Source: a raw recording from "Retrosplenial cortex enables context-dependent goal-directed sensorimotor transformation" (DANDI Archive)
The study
Thirsty head-fixed mice learn to lick for water within 1 s of a 3 ms deflection of one whisker, but only while one of two alternating background noises plays; licking after a tone is always rewarded. The authors ask how context changes the flow of cortical activity from sensation to movement.

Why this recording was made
It is one of many widefield sessions and was not chosen for what it shows. Awake mouse RD039, left dorsal cortex through the cleared skull. GCaMP6f in layer 2/3 excitatory neurons (line inferred): brighter means more population calcium, but blood volume also alters brightness. One dF/F panel, minus each pixel's 25th percentile, -0.9% (black) to +2.5% (white); no haemodynamic, motion or bleaching correction. Anterior right, lateral up, midline along the bottom; top right corner is outside the brain. Pixels 27.8 µm; enlarged 2x. 200 frames, 0-29.85 s, each averaging 15 raw frames (0.15 s); single cells unresolved. Brown noise (whisker not rewarded). Whisker deflection at 2.9 s; no-stimulus trials at 12.0 and 24.5 s; no lick response in any. Other movements are not listed. Approximate positions (x from left, y from top, %): whisker S1 (36,42), whisker S2 (34,26), auditory (26,18), tongue/jaw S1 (61,41), tongue/jaw M1 (74,52), anterolateral motor (80,66), whisker M1/M2 (70,81), retrosplenial (43,90).

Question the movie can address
Does cortical brightness change around the whisker deflection or at other times, and if so where and when?

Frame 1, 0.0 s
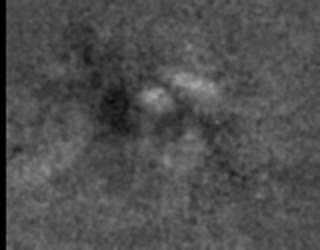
The dorsal cortex of an awake mouse is filmed here as a mosaic of sensory and motor areas, with GCaMP6f reporting pooled calcium, mainly from layer 2/3 excitatory neurons and their processes. A whisker deflection normally excites brainstem and thalamic relays, then whisker S1 and S2 within tens of milliseconds, with whisker motor cortex following; licking is known to engage the tongue and jaw areas and anterolateral motor cortex. Brown noise now tells this thirsty mouse that whisker touch earns no water, so the coming deflection tests how far sensory activity travels when no lick follows.

Before the stimulus, cortex is not uniformly quiet. Tongue/jaw S1 has a raised signal along its lateral side, and a second focus lies between it and whisker S1, probably in face or anterior whisker cortex. A weaker rise lies more medially, perhaps in limb S1. Whisker S1 itself is below its baseline, as is a band reaching toward auditory cortex, while the motor areas stay near baseline. This pattern would fit spontaneous activity or input from face and limb movement, but no movement record confirms that. Uncorrected blood volume could also contribute, so the low signal in whisker S1 does not prove its neurons are inhibited.

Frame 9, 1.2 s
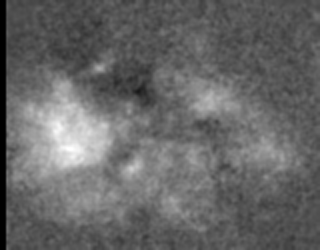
Before any whisker input, posterior cortex switches into a strong active state, centred behind and medial to whisker S1, probably in visual cortex. A modest patch there by 0.5 s holds its strength to 0.8 s, then nearly doubles and spreads by 1.1–1.2 s. This build-up suggests growing recruitment of a local excitatory population. In two GFP mice from the same study, which report no calcium, signal here can rise about as fast, so speed alone does not exclude blood or motion; the compact, vessel-free shape is the better argument for calcium.

The surge is not isolated. Tongue/jaw S1 forms a brief focus at 0.6 s, falls back, and rises again at 1.1–1.2 s together with a region between tongue/jaw M1 and anterolateral motor cortex. Whisker S1 recovers toward baseline, leaving the low signal lateral and anterior to it. A separate medial focus, perhaps trunk or hindlimb S1, is strong at 0.8 s but fades by 1.1 s. In other mouse studies, arousal and facial movement engage such distributed areas; either could act here, as could spontaneous activity or visual input. The coming deflection will therefore meet a changing cortex.

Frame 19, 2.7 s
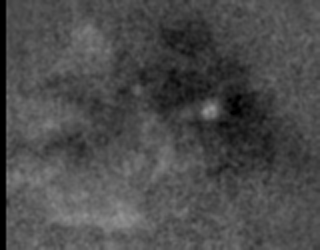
The pre-stimulus episode becomes cortex-wide and then collapses, so the deflection will arrive in a much quieter cortex. At 1.5 s, posterior cortex peaks together with tongue/jaw S1, while probable limb S1 and the region between tongue/jaw M1 and anterolateral motor cortex rise more weakly. Posterior activity is largely gone by 2.0 s, a fall fast enough for GCaMP6f to follow as firing stops. Tongue/jaw S1 outlasts it, with a second focus toward whisker S1 at 2.2–2.4 s, as continuing orofacial input or local recurrent activity might produce. No lick response was scored, but small jaw or face movements remain possible.

Between 2.4 and 2.7 s, lateral face cortex and tongue/jaw M1 drop below baseline, leaving a small spot in tongue/jaw S1 and faint retrosplenial signal. Withdrawn excitation or inhibition could cause this. Delayed blood-volume increase may contribute, although posterior cortex, just as active earlier, darkens less. Whisker S1 is slightly low just before the touch.

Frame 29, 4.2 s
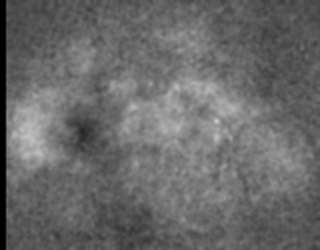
Whisker S1 answers the touch, but its response stays local and brief. A compact rise of about 0.7% appears there by 3.0 s, persists at 3.1 s and is nearly gone by 3.5 s; its gain over nearby cortex exceeds about 96–99% of equal intervals in the clip. Place and timing fit thalamic drive exciting layer 2/3, and two GFP mice show no such focus after touch, though one trial cannot exclude coincidence. No separate S2 or whisker motor focus emerges. Auditory cortex starts rising before the touch but climbs on to peak at 3.3 s, so a sensory share there is possible.

Face and tongue/jaw cortex reach a low in the frame containing the touch; face cortex lifts briefly at 3.0 s and falls again by 3.3–3.5 s, and probable visual cortex drops by 3.8 s. Mice trained to delay licking briefly suppress orofacial cortex after touch (PMC8285666), but this fall began before it. Lost excitation, inhibition or blood volume could contribute; a vessel-like streak beside tongue/jaw S1 at 3.3–3.9 s suggests some vascular or motion signal.

By 4.2 s visual cortex has largely recovered, while activity rises broadly through face, tongue/jaw and frontal motor cortex. Over a second after touch, this probably reflects changing brain state or movement rather than direct sensory relay.

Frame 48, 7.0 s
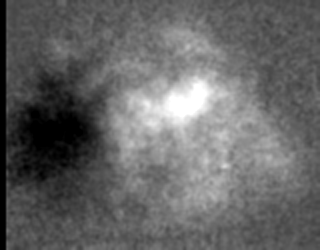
A cortex-wide active state builds and ends within about a second, then face and posterior cortex take turns being active, with no scheduled touch. By 4.7 s nearly all of dorsal cortex is raised, including the retrosplenial margin, with its peak just behind tongue/jaw S1, while the corner outside the brain stays flat, arguing against a lamp fluctuation. Most of this is gone by 5.1 s. A shared arousal or movement-related drive could recruit so many areas together.

Face cortex between whisker S1 and tongue/jaw S1 then falls deeply at 6.2 s, while auditory, visual and posterior whisker regions rise in patches. A small focus between tongue/jaw S1 and M1 persists from 5.7 to 6.6 s. Probable visual cortex then drops abruptly at 6.8 s, and by 7.0 s the pattern has reversed: face cortex and tongue/jaw S1 surge, while whisker S1 and motor cortex rise modestly. Orofacial input with withdrawn or inhibited visual activity could explain this. The tongue/jaw surge outpaces any change there in two GFP mice, which favours calcium; the visual drop does not, so blood volume or motion may share in it.

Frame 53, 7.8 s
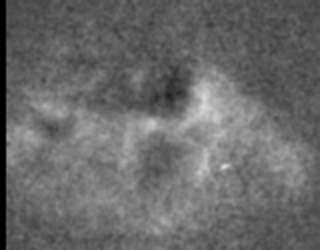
Orofacial cortex fires in repeated pulses, then its active zone contracts and moves forward. The face region just behind tongue/jaw S1 weakens at 7.2 s, surges again across tongue/jaw S1 at 7.4 s, and largely falls by 7.5 s. A smaller pulse follows in tongue/jaw S1 at 7.7 s and fades by 7.8 s, while face cortex behind it and a band toward lateral whisker S1 drop below baseline. Bursts of jaw or face movement, or recurrent excitation cut short by local inhibition, could produce this, but three pulses do not establish a rhythm. The 7.4–7.5 s fall is near the limit of GCaMP6f decay, so brain motion may contribute.

Auditory cortex joins the 7.4 s surge, as does frontal motor cortex more weakly, suggesting shared drive. Posteromedial cortex, near retrosplenial, stays raised at 7.5 s after the face signal falls. Probable visual cortex meanwhile recovers, leaving only a small low patch, so its depression was transient.

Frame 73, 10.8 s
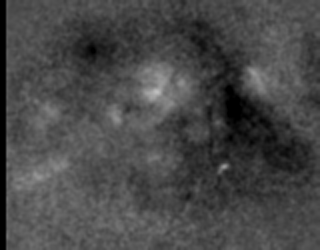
Face cortex swings from strong activity to a deep trough, and the front then leads a brief cortex-wide state, so orofacial areas are not driven as one block. At 8.2 s face cortex surges between whisker and tongue/jaw S1, with a second focus in tongue/jaw S1. By 9.3 s the same face region is far below baseline, yet visual cortex is raised and a small focus between tongue/jaw S1 and M1 persists from 8.9 s. Lost excitation or local inhibition could explain the trough. Delayed blood volume fits its place and lag, and the recovery by 9.8 s is no faster than calcium-free changes in two GFP mice, so it stays possible.

At 9.9–10.1 s tongue/jaw S1 reaches the display ceiling and activity runs along the frontolateral margin to anterolateral motor cortex. Auditory, visual, whisker and retrosplenial cortex are all raised by 10.2 s, and at 10.4 s whisker S1 and face cortex outlast the front without a scheduled touch, perhaps through self-generated whisking or arousal.

By 10.8 s face cortex stays modestly raised while the frontolateral margin falls sharply, about a second after its own peak. Delayed blood volume fits that lag, so this drop need not mean silenced motor neurons.

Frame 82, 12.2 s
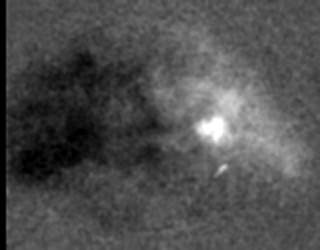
Cortex settles briefly, then splits into an active orofacial-frontal half and a depressed posterior half, without any touch. The frontolateral drop lifts between 10.8 and 11.4 s while signal just beyond its edge hardly changes, which fits a passing blood-volume change or returning excitation at least as well as motion. Face cortex is back near baseline by 11.7 s.

At 11.9 s activity begins to rise along tongue/jaw S1 and the frontolateral margin toward anterolateral motor cortex, as medial cortex falls. At 12.2 s a compact population between tongue/jaw S1 and M1 surges to the display ceiling. This jump of over 1% in one frame exceeds any there in two GFP mice and fits synchronous firing, probably linked to jaw, tongue or forelimb movement; no lick response was scored. A weaker, branched signal there at 11.4–11.7 s looks partly vascular, so it is not clear neural build-up.

Visual, auditory and posterior whisker cortex are low by 12.0 s and visual cortex deepens at 12.2 s. Withdrawn excitation or inhibition could explain this, though motion remains possible. The split began before the trial at 12.0 s, which delivered no stimulus, so it is probably internally or movement driven.

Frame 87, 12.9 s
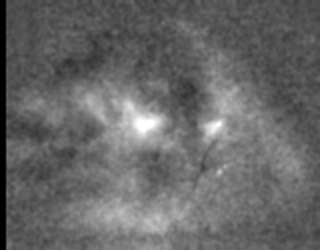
Activity shifts toward somatosensory and then posteromedial cortex as the posterior depression lifts. A population at the anteromedial edge of whisker S1, perhaps reaching limb S1, appears at 12.4 s, weakens slightly, then grows from 12.8 s to reach the display ceiling by 12.9 s. A band behind it in posterior whisker cortex rises from 12.6 s, and cortex near retrosplenial joins by 12.9 s. With no scheduled touch, self-generated whisking or limb movement could drive this, as could spontaneous recruitment.

Visual cortex is deepest at 12.3 s and largely recovers by 12.9 s, so its depression was transient. Face cortex behind tongue/jaw S1 falls at 12.3 s and stays low.

The focus between tongue/jaw S1 and M1 almost vanishes at 12.4 s and returns at 12.6 s, with a brief lateral partner. That drop strains GCaMP6f decay, and a dark vessel-like line strengthens beside it, so motion probably contributes and my earlier reading of synchronous firing is less secure.

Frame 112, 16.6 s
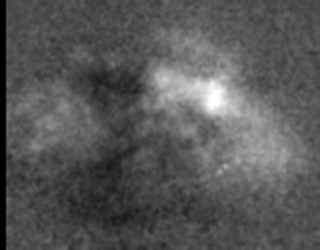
After one more orofacial-frontal pulse, the front of cortex goes deeply low, and activity then passes through face and whisker cortex before returning forward. Tongue/jaw S1 and M1 surge at 13.2 s, then tongue/jaw and frontal motor cortex fall to the display floor by 13.5 s, while whisker S1, visual and auditory cortex stay raised. Delayed blood volume from the whole burst fits: a remnant at 14.1 s sits near the earlier focus between tongue/jaw S1 and M1, and the trough extends along a vessel. But the fall takes only 0.3 s, and the equally strong focus beside whisker S1 leaves no comparable trough, so lost excitation, inhibition or motion may add.

Face cortex behind tongue/jaw S1 surges by 14.1 s; the strongest signal lies in face cortex and near lateral whisker S1 at 14.6–14.7 s and in face cortex again at 15.5 s, while tongue/jaw S1 dips. After a lull at 16.1 s, a compact face population fires abruptly at 16.2–16.4 s, and activity then moves forward into tongue/jaw S1 and, modestly, motor areas by 16.6 s, as lateral whisker and posteromedial cortex drop. That abrupt onset exceeds one-frame changes in two GFP mice, so it is probably calcium. No touch is scheduled, so orofacial movement or spontaneous state changes are the likely drivers.

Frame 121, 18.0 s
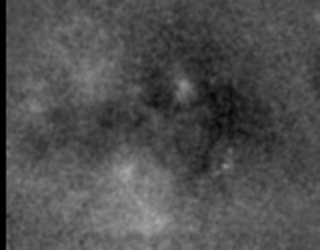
Activity runs from orofacial and visual cortex into a brief cortex-wide state, then breaks into separate islands and fades. Visual cortex joins tongue/jaw S1 at 16.8 s, filling a compact zone behind whisker S1. By 17.1 s most areas are modestly raised, including those low at 16.6 s, as a shared arousal or movement drive might produce.

The same visual zone falls below baseline by 17.4 s, is deepest at 17.6–17.7 s and mostly recovers by 18.0 s. Withdrawn excitation or inhibition fits; blood volume or motion may add. Meanwhile a small focus persists at its lateral border, auditory cortex rises, and two adjacent populations medial to whisker S1, probably limb or trunk S1, reach the ceiling at 17.7 s. Limb or postural movement could recruit them.

By 18.0 s these islands have faded to modest levels, and tongue/jaw S1 and neighbouring motor cortex are deeply low. Frontal motor cortex fades from 17.4 s, so delayed blood volume could deepen its trough. Tongue/jaw S1 was still active at 17.7 s and falls within one frame, which fits ending excitation better than a slow vascular lag, though motion remains possible.

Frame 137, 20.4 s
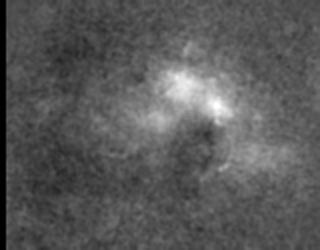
The frontal trough deepens and then lifts, and activity re-forms in lateral sensory cortex before concentrating in orofacial areas. At 18.5 s cortex between tongue/jaw S1 and M1 reaches the display floor, with anterolateral motor cortex also low. That lag after the earlier peak fits delayed blood volume, which in awake mice trails activity by about 1.5 s (PMC10592480). Much of the trough lifts by 18.8 s; calcium-free signal in two GFP mice can change this fast, so returning excitation is possible but not shown.

Populations near the auditory–S2 border are raised at 18.5 s. By 19.2 s face cortex behind tongue/jaw S1 and the frontolateral margin join them. The auditory focus then fades and turns low by 20.0 s, as visual or posterior cortex rises briefly.

Face cortex stays modestly active from 19.2 s, tongue/jaw S1 forms a brief focus at 19.8 s, and by 20.4 s both approach the display ceiling, with anterolateral motor cortex modestly raised. Without a scheduled touch, jaw or face movement could drive this repeated recruitment, as could recurrent excitation. The dark band medial to it looks partly vascular, so it is weak evidence for inhibition.

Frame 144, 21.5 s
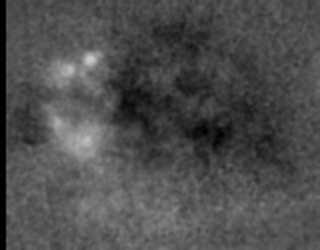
Orofacial and frontal cortex fire in two linked pulses, and activity then moves to posterior sensory cortex. By 20.7 s face cortex and tongue/jaw S1 fill with signal to the display ceiling, and anterolateral motor cortex rises with them. Most of this falls by 21.0 s. At 21.3 s tongue/jaw S1 surges again and the frontal margin rises too, without as much face cortex behind it. This pairing would fit known sensory–motor coupling, probably engaged by a jaw or face movement.

By 21.5 s whisker S1, face and frontal cortex are deeply low. The drop after 21.3 s outpaces comfortable GCaMP6f decay. Delayed blood volume from the 20.7 s peak, unmasked as firing stops, could add to it, as could motion.

Two compact populations in or near auditory cortex persist from 21.1 s, and visual cortex strengthens by 21.5 s. Continuous brown noise alone does not explain their timing, so internal state is a likelier driver.

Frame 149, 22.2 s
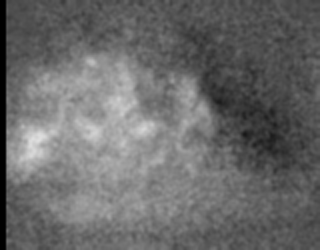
Posterior and somatosensory cortex re-enter a shared active state that advances toward the front, while the orofacial-frontal trough deepens and then partly lifts. Visual activity shifts toward the posterior edge of cortex, and a compact population medial to whisker S1, perhaps trunk or limb S1, peaks at 21.8 s. A second, more anterior limb-like focus grows by 22.1 s, and posteromedial cortex is modestly raised. Whisker S1 recovers after 21.8 s and is clearly active by 22.2 s with no scheduled touch, so arousal, whisking or postural movement are likelier drivers.

Tongue/jaw S1 meanwhile reaches the display floor at 21.6–21.9 s, about a second after its 20.7 s peak but only half a second after the 21.3 s pulse. Delayed blood volume from the first peak fits, with lost excitation adding after the second. Much of this lifts by 22.2 s, at a rate that calcium-free signal in two GFP mice can match, so returning excitation, vessels or motion remain open; the branched edge at 22.2 s looks partly vascular. Frontal motor cortex remains low, so this recruitment has not reached it. The paired auditory foci fade to one weak remnant.

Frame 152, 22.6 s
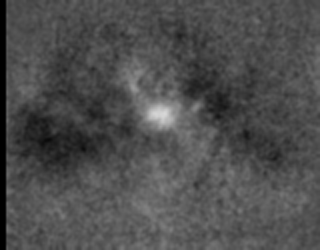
The shared posterior-somatosensory state collapses, leaving one compact active population between whisker S1 and tongue/jaw S1. Face cortex behind tongue/jaw S1 flares at 22.4 s. The strongest signal there then shifts about 1 mm posteromedially by 22.5 s, and it remains as an isolated focus at 22.6 s, probably in anterior whisker or forelimb S1. Lateral spread of excitation could carry it, but successive face and limb inputs would look the same. Frontal motor cortex has not joined by 22.6 s.

Visual cortex and the population behind whisker S1 stay active until 22.5 s, then fall below baseline by 22.6 s, while whisker S1 fades too. Synchronous loss of excitation or inhibition could end this activity. The drop outpaces GCaMP6f decay, so motion or delayed blood volume probably adds. The trough at tongue/jaw S1 deepens at 22.5 s and then lifts partly, with anterolateral motor cortex still near or below baseline.

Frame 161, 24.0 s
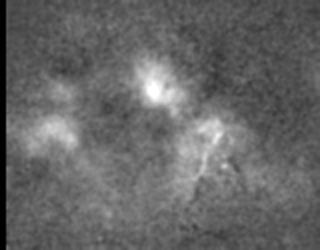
Activity appears at the front of cortex, then returns to face and visual cortex. The focus between whisker and tongue/jaw S1 persists at 22.8 s as a second population appears lateral to tongue/jaw S1. By 23.1–23.3 s tongue/jaw S1, M1 and anterolateral motor cortex are broadly raised; an advance from face cortex or separate orofacial recruitment fits equally well. But signal rises first at 23.0 s in a patch beyond the usual frontolateral border, so motion or stray light probably contributes to this frontal rise.

Meanwhile visual cortex is deeply low at 22.8 s, whisker S1 and medial cortex follow, and retrosplenial cortex swings from raised to very low by 23.4 s. Face cortex is deepest at 23.6 s, about a second after its activity, as delayed blood volume predicts, though lost excitation may add.

Face cortex then jumps to the display ceiling at 24.0 s, gaining over 2% in one frame, more than any change there in two GFP mice, so calcium is likely; visual cortex strengthens from 23.6 s. Face movement or spontaneous recruitment could drive this before the no-stimulus trial. A bright vessel line medial to tongue/jaw areas suggests motion or vascular change, weakening any neural reading there.

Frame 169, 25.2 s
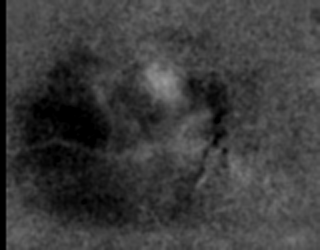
Face cortex carries an active state across the no-stimulus trial, then posterior cortex shuts down abruptly around it. The face population weakens at 24.1 s and surges again at 24.3 s together with tongue/jaw S1 and frontal motor cortex, as signal rises broadly from lateral to medial cortex; this peaks before the 24.5 s trial, so the trial cannot have caused it. Tongue/jaw S1 then fades, while auditory cortex joins modestly at 24.6 s, frontal motor cortex stays raised, and face cortex remains strong to peak again at the display ceiling at 24.9 s. Facial movement or a spontaneous state change could sustain this.

Cortex between tongue/jaw S1 and M1 darkens from 24.6 s and is very low by 25.1 s. The trough runs along the vessel that was bright at 24.0 s, so vascular change or motion probably contributes.

Between 25.1 and 25.2 s visual and posteromedial cortex plunge, while face cortex only fades. Synchronous withdrawal of excitation or inhibition could start this, but the drop outpaces GCaMP6f decay, so motion or blood volume probably adds.

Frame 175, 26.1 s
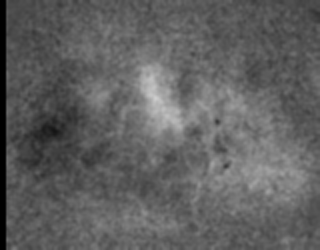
Face cortex re-ignites after a brief lapse while visual cortex goes through a longer depression, so front and back recover on separate schedules. The face focus behind tongue/jaw S1 vanishes by 25.4 s. A new one appears anteromedial to it at 25.5 s, spreads laterally to peak at 25.8 s, then narrows to a strip along the anterior edge of whisker S1 by 26.1 s. Renewed face or whisker movement, or recurrent excitation, could drive this.

Posteromedial cortex rebounds by 25.4 s, and retrosplenial cortex forms a focus at 25.5 s that dips and returns at 25.9 s. Visual cortex stays at the display floor until about 25.8 s and has largely recovered by 26.1 s. Returning excitation could lift both, but calcium-free signal in two GFP mice changes as fast, and one shows a similar round trough, so blood volume or motion may account for much of this depression.

By 26.1 s anterolateral and whisker motor cortex rise modestly, probably with movement or arousal; the trough beside tongue/jaw S1 shrinks to vessel-like spots, supporting a vascular contribution.

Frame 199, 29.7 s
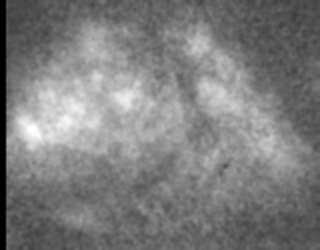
Cortical activity passes from orofacial-frontal areas to sensory areas, and the recording nears its end in a widespread active state without any scheduled touch. At 26.7 s tongue/jaw S1 and the margin toward anterolateral motor cortex surge, with face cortex behind them low since 26.4 s. By 27.2 s the front is near baseline and compact auditory and visual foci appear. Face cortex rises from 27.5 s, peaks at 27.8 s, dips, and sharpens to a focus at 28.5 s, as auditory and posteromedial cortex, including retrosplenial, turn low. Local excitation with inhibition elsewhere could separate these areas, though delayed blood volume fits the auditory trough a little over a second after its peak.

Visual cortex builds modestly by 29.1 s. By 29.7 s it is near the display ceiling, with whisker S1, auditory cortex and the frontolateral margin raised; a strip of face cortex and most medial cortex lag. The unchanged corner outside the brain argues against a lamp fluctuation. Arousal or movement is the likely shared drive. Whisker S1 activity alone therefore cannot identify touch here.

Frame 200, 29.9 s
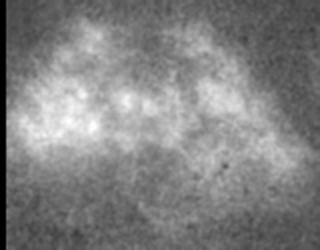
The widespread sensory state holds to the end of the recording, while its local peaks rearrange within it. Visual cortex stays strongly active, but its brightest point at the posterior edge fades, and a new focus appears at its border behind and medial to whisker S1. Auditory cortex strengthens slightly. Whisker S1 keeps its focus and a neighbouring one emerges just in front, as the lagging strip of face cortex partly fills; whisking or local recurrent excitation could recruit these adjacent populations. The frontolateral margin remains raised, whereas medial cortex stays low and a faint patch near retrosplenial fades. These shifts span one frame, so they show no direction of spread.

Across this session, whisker S1 rose briefly after the touch, but larger changes occurred repeatedly without it. Internal state and movement probably drive most of them, with an unresolved vascular and motion contribution. One touch cannot show how context altered its cortical spread.

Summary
The dorsal cortex links sensory and motor areas through thalamic input and recurrent excitation, and GFaMP6f is not the only source of the signal here: GCaMP6f reports pooled calcium, mixed with blood-volume change and some motion. Activity came as brief, shifting episodes. Posterior and orofacial areas peaked together at 1.5 s, then quietened, with face and tongue/jaw cortex low as the 2.9 s touch arrived. Whisker S1 rose locally at 3.0–3.1 s and had nearly faded by 3.5 s; auditory cortex, already rising, peaked at 3.3 s. A cortex-wide state followed at about 4.7 s, too late to be direct relay, and another at 10.2 s.

Thereafter tongue/jaw S1 and face cortex pulsed repeatedly (7.0–8.2, 9.9–10.1, 20.4–21.3, 24.0–24.9 s), sometimes with frontal motor cortex, while visual, limb-like and auditory populations rose on other schedules. Deep troughs often followed, as at 18.0 s in front and 22.6 s in visual cortex. Visual, whisker, auditory and frontolateral cortex were active together at 29.7–29.9 s. Movement and arousal are probable drivers, but neither was recorded.

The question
Partly answered. Brightness clearly changes at many times and places. Around the deflection, a compact whisker S1 rise of about 0.7% appears at 3.0–3.1 s and is nearly gone by 3.5 s, without a distinct S2 or whisker motor focus. Its gain over nearby cortex exceeds about 96–99% of equal intervals, and two GFP mice show no such focus, so it fits a touch response; one trial cannot exclude coincidence, and 0.15 s averaging hides the order of areas. Orofacial cortex fell around the touch but had begun falling before it. Larger changes occur without touch, at 1.5, 4.7, 10.1, 20.7 and 29.9 s. Signal was already changing before both no-stimulus trials (12.0, 24.5 s), so those trials need not have caused it. With one context, one touch and no lick, the movie cannot show how context alters flow from sensation to movement.

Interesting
1. Frontal and orofacial peaks tend to be followed about 1–1.4 s later by troughs (9.9 to 10.9 s, 17.3 to 18.5 s in frontal cortex). Delayed blood volume could explain this, since it trails activity by about 1.5 s in awake mice (PMC10592480); I am moderately sure it contributes. Troughs come and go no faster than calcium-free signal in two GFP mice, so speed does not prove inhibition; only the sharpest orofacial rises, over 1.5% in one frame, outpace those mice. A spot in frontal cortex is bright at 7.8 and 18.0 s but dark at 29.9 s, suggesting motion or vessel change. Simultaneous reflectance imaging would test this.

2. Face and visual cortex sometimes oppose each other (7.0, 25.8 s), yet rise together at 24.0 s, and over the clip they are almost uncorrelated (r about 0.15). Facial movement might engage one area while internal state sets the other. Confidence is low. Face and pupil video, with correlations across many sessions, could test it.

3. Compact populations recur between whisker and tongue/jaw S1 (0.0, 16.2, 22.6 s). They may represent particular face or forelimb parts. Confidence is low to moderate. Mapping by light touch, then two-photon imaging, would show whether the same neurons return.

